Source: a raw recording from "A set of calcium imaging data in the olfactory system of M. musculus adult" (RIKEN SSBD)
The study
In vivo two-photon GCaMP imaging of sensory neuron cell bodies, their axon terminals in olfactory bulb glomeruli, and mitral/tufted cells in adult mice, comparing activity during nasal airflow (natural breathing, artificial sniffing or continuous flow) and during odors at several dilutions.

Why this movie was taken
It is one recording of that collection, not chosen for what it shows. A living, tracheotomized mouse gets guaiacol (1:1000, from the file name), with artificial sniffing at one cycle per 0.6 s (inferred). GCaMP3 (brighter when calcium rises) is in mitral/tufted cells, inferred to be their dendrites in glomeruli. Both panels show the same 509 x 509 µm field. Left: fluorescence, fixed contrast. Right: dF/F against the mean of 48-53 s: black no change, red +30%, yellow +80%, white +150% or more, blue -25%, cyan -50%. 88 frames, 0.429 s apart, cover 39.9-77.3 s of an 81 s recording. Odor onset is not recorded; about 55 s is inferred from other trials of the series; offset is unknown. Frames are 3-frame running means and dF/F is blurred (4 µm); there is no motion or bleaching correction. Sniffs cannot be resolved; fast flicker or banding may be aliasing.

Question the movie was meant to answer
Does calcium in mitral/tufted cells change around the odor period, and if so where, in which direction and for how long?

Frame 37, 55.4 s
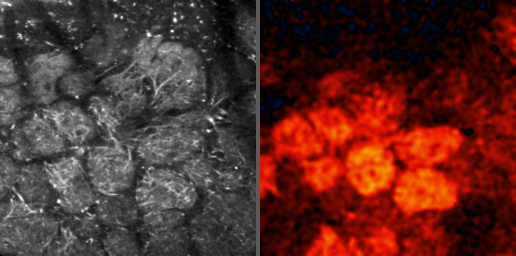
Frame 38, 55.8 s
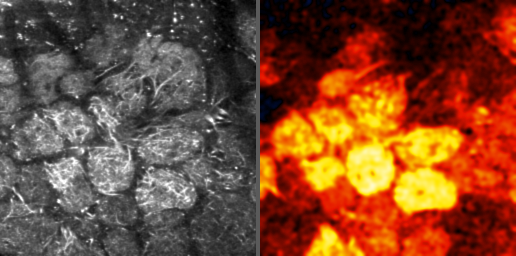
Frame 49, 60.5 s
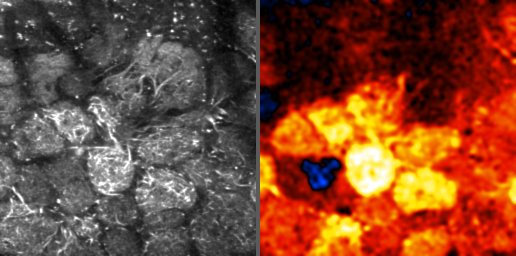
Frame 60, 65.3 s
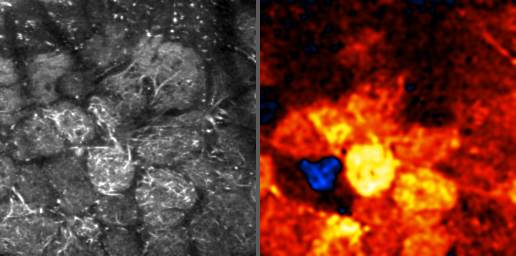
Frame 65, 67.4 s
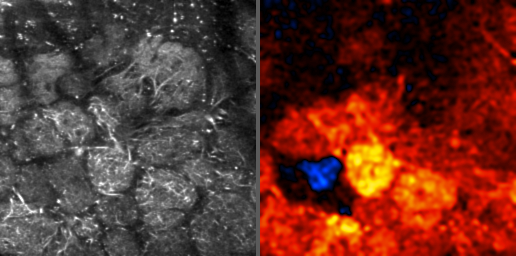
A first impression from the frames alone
Output tufts of one glomerulus switch from strong excitation to deep, lasting suppression while odor is probably still present. Frames show a rise at 55.4-56.7 s to about the strength of strong partners, collapse to reference by 58.8 s, then a slow deepening to about -20% that holds to 77.3 s. Adjacent tufts stay excited, and the low fills a bordered territory, so focus drift is a poor explanation. Two time scales, a fast collapse and a slow deepening without recovery, suggest two processes, for example recruited interneuron inhibition followed by loss of tonic airflow drive or receptor silencing (inference). Simple receptor adaptation should return tufts to rest, not below it. The suppression also outlasts the drop at 67 s by more than 9 s.

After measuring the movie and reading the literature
One smell-map unit fires, then shuts off
Around a presumed smell delivery, the output-cell dendrites of one of 20 measured units in one mouse's smell centre light up for about two seconds, then go dimmer than at rest and stay so until the recording excerpt ends, in all three repeats; the cause is untested.

What cannot be shown comes first. There is no blank-air trial, stimulus trace, input imaging or second animal, so odor dependence and cause are untested.

Each glomerulus collects input from one receptor type and passes it to mitral/tufted dendrites. Of 20 glomerular regions measured, one switches sign during the presumed odor, in 3 of 3 trials. In the main movie it rises to +116% at 56.2 s, like strong partners (+105 to +141%), crosses rest at 58.8 s, and sits at -16% by 64-67 s and -22% by 75-77 s, while the round leader is still +96% at 64-67 s. The trials are separate recordings.

To reduce light from active surroundings I measured contrast of the unit's own fine dendrites. It falls to about 0.36 of baseline by about 60 s and stays flat to 77 s in all trials, whatever display gamma is assumed (0.31-0.42). It is the only sizeable region with such loss, inside a unit that fluctuated as one beforehand. The lower part of the streaked territory is mainly excited.

The reader's fast-then-slow course is real in brightness. My first fit missed this; a better-started fit favours two components in 3 of 3 trials. The slow part is not seen in resolved dendrites. It partly tracks surround light, but the coefficient differs between time windows, so contamination is not proven to explain all of it. Two neural processes are not required and not excluded.

Could processing have made this? The 3-frame running mean can blur timing but cannot produce a lasting low. The 48-53 s reference does not create it: brightness at 40-48 s was equal or higher (+1 to +5%). Data are one focal plane, not a projection; small motion and blur shams do not reproduce the loss. The excerpt ends at 77.3 s, so recovery is unseen within a trial, although baseline is alike across trials.

Against uniqueness, the left, wide and middle units undershoot weakly after 73 s (-2 to -6%) and one edge unit is slightly low without excitation.

A fall below rest needs resting activity, which glomeruli have (PMC13116878). I favour lost sensory drive (about 40%) over lateral or local inhibition (about 35%). PMC8059884 cuts both ways: suppressed calcium was very rare where glutamate was excited, yet calcium suppression was commoner than glutamate suppression under anesthesia. That paper is also the nearest known result, with biphasic glomeruli in 3.5% of pairs. What is left as new is the long hold and flat floor in one unit. The likely source paper could not be read and may plot this recording.

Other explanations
1. Lateral or local GABAergic inhibition of the tufts (about 35%). For: many active neighbours; calcium suppression exceeds glutamate suppression in anesthetized mice (PMC8059884). Against: only 1 of 20 units; no release at 67 s, though a floor could hide it.

2. Intrinsic after-burst hyperpolarisation or block in mitral/tufted cells (about 10%). Against: the leader and dendrite-rich units peak as high or higher (+144, +131%) without undershoot.

3. Two neural processes, fast then slow (the reader's reading): about 20%, as an overlay on any cause. For: two exponentials win for brightness in 3 of 3 trials from 57.8 s; surround coefficient is unstable. Against: texture is flat after about 60 s in 3 of 3 trials; part of the slow fall tracks surround light. A slow fall in diffuse processes of this unit is not excluded.

4. Motion, focus, bleaching or blood absorption (about 3%). Shift <=0.35 px; sham shift gives texture 0.97-0.98 and 1-px blur 0.63-0.70, not 0.36; streak and gap pixels both fall; baseline brightness equal across trials (0.308, 0.320, 0.308). There is no red reference channel.

5. Airflow change rather than odor (about 10%, overlapping): no stimulus trace.

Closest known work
PMC8059884 (opened by passages), nearest. Same: mitral/tufted glomeruli; biphasic excitation-then-suppression in glutamate in 3.5% (26/748) of glomerulus-odor pairs; suppressed calcium in 1.8% of pairs anesthetized, 21% awake. Differs: odors of 2-4 s. Left as new: only the long hold (>18 s, past the field-wide drop) and the flat texture floor, in one unit.

PMC11908152 (opened by passages). Same: mixed excited and suppressed mitral/tufted glomeruli in one field. Differs: fall with rising dose, stated not to be rapid adaptation.

PMC13116878 (opened by passages). Glomerulus-specific basal activity driven by receptor firing, airflow and cholinergic input, which explains how calcium can fall below rest. No odor-triggered shut-off in the passages read.

PMC5719977 (opened by passages). Mitral cell adaptation to background odors measured to 35-40 s, Thy1-GCaMP3; declining excitation of cells.

PMC5890244 (opened by passages). Sister cells with excitatory or inhibitory spike responses to one odor.

PMC7335155 (opened by passages). Inhibitory responses in receptor neurons and glomeruli.

PMC4585128 (abstract only). Habituation reflects reduced receptor input.

Inagaki et al. 2020 (not opened, cited in PMC11908152).

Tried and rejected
My first single-exponential claim: overturned by a better-started fit (a check against). 'Surround light explains the slow deepening': reduced to 'part of it', since the coefficient is unstable. Defocus and motion: sham blur, sham shift, registration, streak and gap pixels. Gamma: 0.31-0.42 under altered gamma. Duplicate trials: noise correlation about 0. First region seed missed the unit (label 0); its traces were discarded and redone. Other units with the same switch: none of 19; weak late undershoots only. PMC3610170 passages on suppression: nothing relevant.

